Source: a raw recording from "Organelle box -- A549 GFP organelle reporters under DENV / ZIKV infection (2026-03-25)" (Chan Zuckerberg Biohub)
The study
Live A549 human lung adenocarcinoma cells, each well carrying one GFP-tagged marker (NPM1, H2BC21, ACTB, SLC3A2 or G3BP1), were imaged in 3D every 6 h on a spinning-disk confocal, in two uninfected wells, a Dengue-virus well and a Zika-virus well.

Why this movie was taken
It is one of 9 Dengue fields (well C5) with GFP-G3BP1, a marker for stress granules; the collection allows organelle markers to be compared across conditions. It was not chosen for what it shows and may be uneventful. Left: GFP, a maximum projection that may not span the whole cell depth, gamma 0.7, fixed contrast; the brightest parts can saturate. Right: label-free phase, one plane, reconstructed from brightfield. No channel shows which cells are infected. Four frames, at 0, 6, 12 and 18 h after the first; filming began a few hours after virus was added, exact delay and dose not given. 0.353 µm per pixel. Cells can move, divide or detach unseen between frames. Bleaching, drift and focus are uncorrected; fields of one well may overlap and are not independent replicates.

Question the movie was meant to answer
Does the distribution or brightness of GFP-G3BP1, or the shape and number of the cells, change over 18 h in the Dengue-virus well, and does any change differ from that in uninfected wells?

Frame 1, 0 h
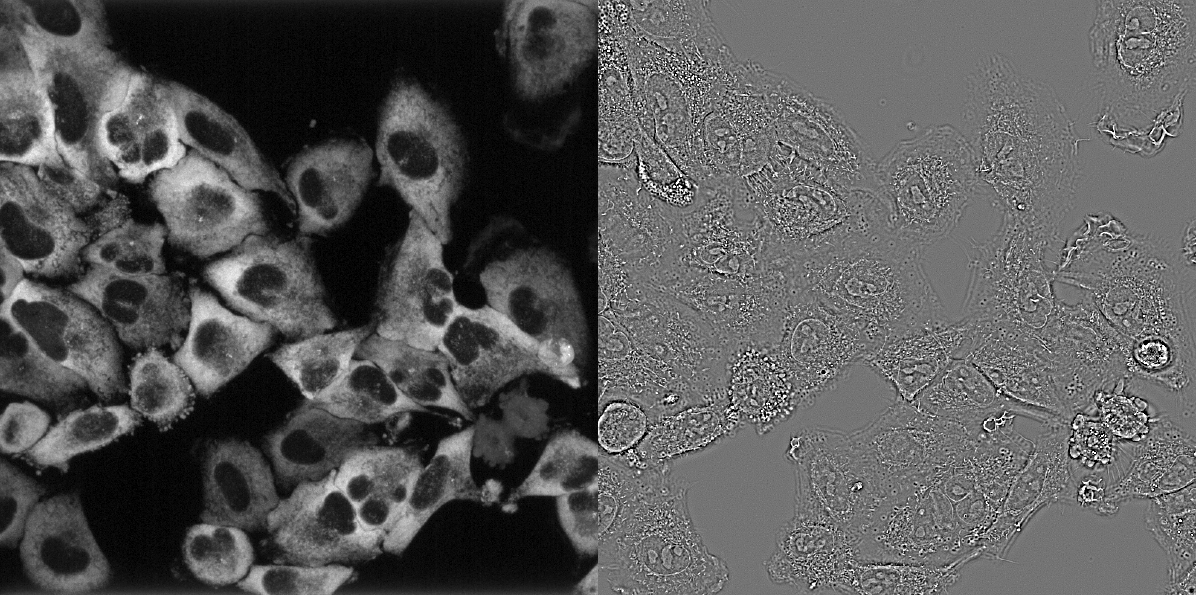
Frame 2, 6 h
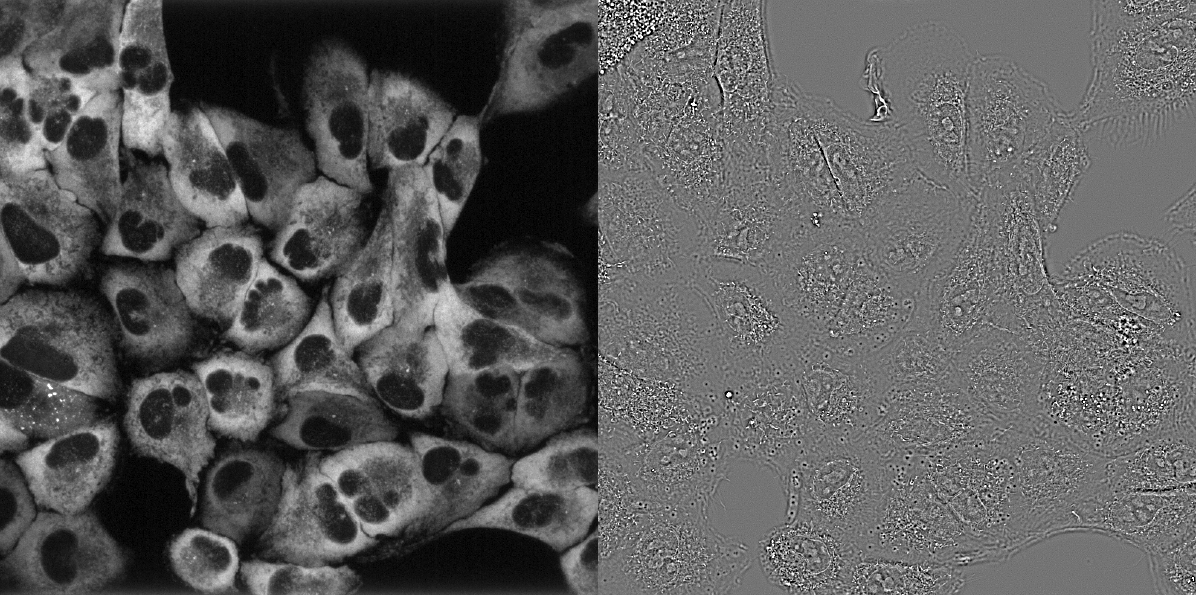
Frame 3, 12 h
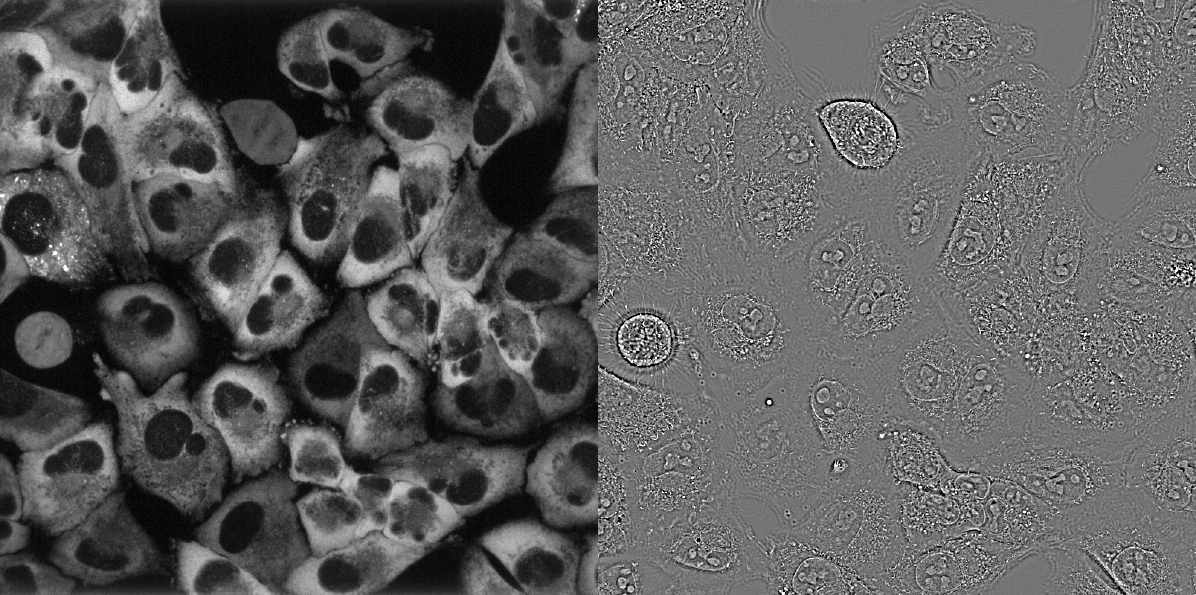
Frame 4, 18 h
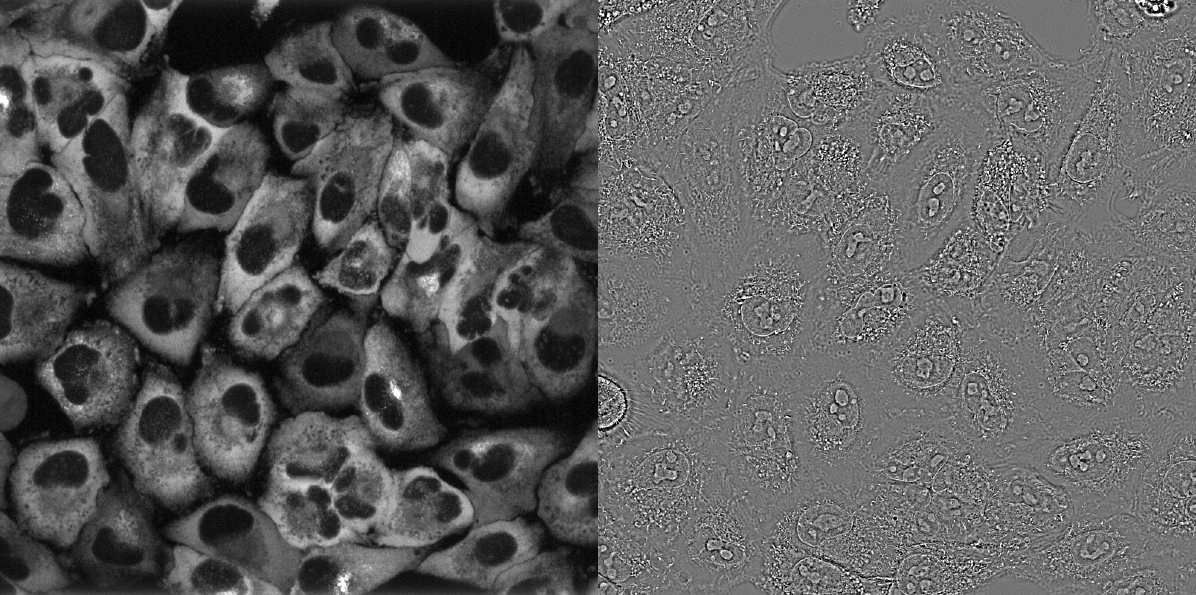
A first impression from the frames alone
One probably trackable cell turns a faint juxtanuclear zone into a bright, ring-like G3BP1 patch between its nuclear lobes. Seen: at 12 h this cell has a slightly granular grey zone in the bay between its two nuclear lobes. At 18 h a cell at nearly the same place, with the same crescent-plus-lobe nucleus, has a clearly brighter patch there with an uneven, partly ring-like outline. This suggests that patches build up in place, from a faint precursor at 12 h, rather than arriving with new cells. Known: this bay commonly holds the centrosome, Golgi and perinuclear ER, and Zika-infected cells can gather G3BP1 near double-stranded RNA. Inference: G3BP1 may be recruited to replication membranes or collected as aggregate. Identity across 6 h is likely but not certain.

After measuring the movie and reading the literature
Stress-granule protein gathers beside one cell's nucleus
In one probably tracked lung cell in a dengue-exposed well, a dim zone beside the nucleus at 12 h held a compact patch, about 4 µm wide, of the stress-granule protein G3BP1 at 18 h; whether virus caused it was not tested.

What could not be tested comes first. No channel shows infection, no single planes are available, and the patch is not co-stained, so neither a viral cause nor the structure involved can be shown. The other patch cells were not tracked back in time.

What is seen: in 1 of 1 probably tracked cell, the bay between two nuclear lobes is dim at 12 h and holds a compact bright G3BP1 patch at 18 h. With display gamma undone, the patch area rises from 0.285 to 0.539 while its surroundings stay near 0.27. Against neighbouring cytoplasm only, the ratio goes from about 1.35 to 2.12. The cell as a whole dims from 0.360 to 0.317, and shift and saturation are negligible. The patch covers 9-19 µm² and is a solid blob with one faint arc, so 'ring-like' is only partly right, and nothing focal marks its site at 12 h.

One fact tempers this: the patch is no brighter than the same cell's peripheral cytoplasm was at 12 h. It may be redistribution. Phase shows the bay filling with granules and the nuclear lobes changing, so the cell was reorganised. A maximum projection of unknown depth could also create such a patch by adding overlying cytoplasm; dark, sharp nuclei argue against this but do not exclude it.

Is it tied to infection? With labels hidden, I scored distinct juxtanuclear patches at 18 h in 14 of 58 candidate zones from three infected fields (dengue 8 of 32, Zika 6 of 26) and 1 of 31 from three uninfected fields. Against this, automatic counts separate dengue only weakly (22 of 303 peaks, against 16 of 349 uninfected; Zika 22 of 121). They barely change in this field from 6 to 18 h and also rise in one uninfected field. One uninfected cell matches the target's ratio. I had seen most fields before scoring, and each virus has one well, so fields are not independent.

The best explanation, about 50%, is infection-associated gathering of G3BP1 at the cell centre, formed in place. Non-viral repacking is about 30%, projection about 15%. The nearest paper opened, PMC6613768, already shows G3BP1 colocalising with dsRNA in fixed Zika-infected cells. PMC10754076 shows replication compartments converging beside the nucleus, and PMC4081823 links G3BP1 to dengue RNA. With SARS-CoV-2, G3BP1 is instead excluded from the replication organelle (PMC10830107).

What is left as new is small: one live before-and-after view of a probable single cell in a dengue-exposed well. The dataset has no paper.

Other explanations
1. Non-viral repacking of cytoplasm and organelles in the nuclear bay (centrosome, Golgi, ER, cell thickening, nuclear lobe movement). About 30%. For: the bay filled with granules in phase, lobes changed, and the patch is no brighter than the 12 h periphery; 1 uninfected cell has an equal ratio. Against: the skew of scored patches, 14 of 58 versus 1 of 31.
2. Projection or focus. About 15%. A maximum projection of unknown depth could include overlying bright cytoplasm at 18 h and not at 12 h. For: no single planes available; a field of cells can settle or thicken over 6 h. Against: nuclei stay dark and sharp and the whole-cell signal falls. Not excluded.
3. Ordinary compact stress granules. About 5%. Against: this cell lacks the scattered sharp dots of clear stress-granule cells in DENV_7 and ZIKV_0.
4. Two different cells at 12 and 18 h. About 10%, overlapping with the above. For: 6 h gap, changed lobe proportions. Against: neighbours keep their places.
5. Saturation, bleaching, display or noise. Under 2%: negligible saturation, fixed contrast, patch of 75 px or more.

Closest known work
NEAREST: PMC6613768 (opened passages). In fixed Zika-infected cells G3BP1, diffuse in mock cells, strongly colocalises with dsRNA and partly with NS5. Same: G3BP1 becomes focal in flavivirus infection. Differs: Zika, fixed cells, viral markers, no tracking. Left as new: only a live before-and-after view of one probable cell in a dengue-exposed well, without a viral marker.
- PMC10754076 (opened passages): live imaging of Zika replication compartments converging beside the nucleus (about 16-28 h after infection); dengue also replicates in perinuclear compartments. Differs: ER marker; a search of its text for 'G3BP1' returned no passage on it. The timing is for Zika.
- PMC4081823 (opened passages): G3BP1 colocalises with dengue-2 RNA in HuH-7, partly in puncta, with slight stress-granule induction. Differs: fixed cells; no juxtanuclear patch in the passages read.
- PMC8857493 (opened passages): stress-granule signals next to the replication organelle, partly overlapping dsRNA; JEV and dengue promoted stress granules only with a VCP inhibitor. Fixed cells.
- PMC10830107 (opened passages): G3BP1-dependent condensation of West Nile and Zika RNA; with SARS-CoV-2, G3BP1 is excluded from the replication organelle, a counter-example to recruitment.
- PMC12282152 (abstract only): an arterivirus recruits G3BP1 to replication sites without true stress granules.

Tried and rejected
- A simple smoothed-ratio blob detector did not separate conditions; it picked edges and gaps between nuclei.
- The cytoplasm-normalised detector separated Zika (22 of 121) but dengue only weakly (22 of 303) from uninfected (16 of 349). The clear contrast came only from visual scoring with hidden labels, by one scorer who had seen most fields.
- A true ring: rejected by the radial mean.
- Tracing to 6 h: a lobed-nucleus cell near (265,300) is possible but not secure.
- Nuclei were segmented in two of the three uninfected fields only (61; infected fields 154), so patches per nucleus are not given for the whole set.
- Not run: tracking other patch cells back to 12 h; hidden scoring at 0 h. Not testable here: single planes, viral markers.

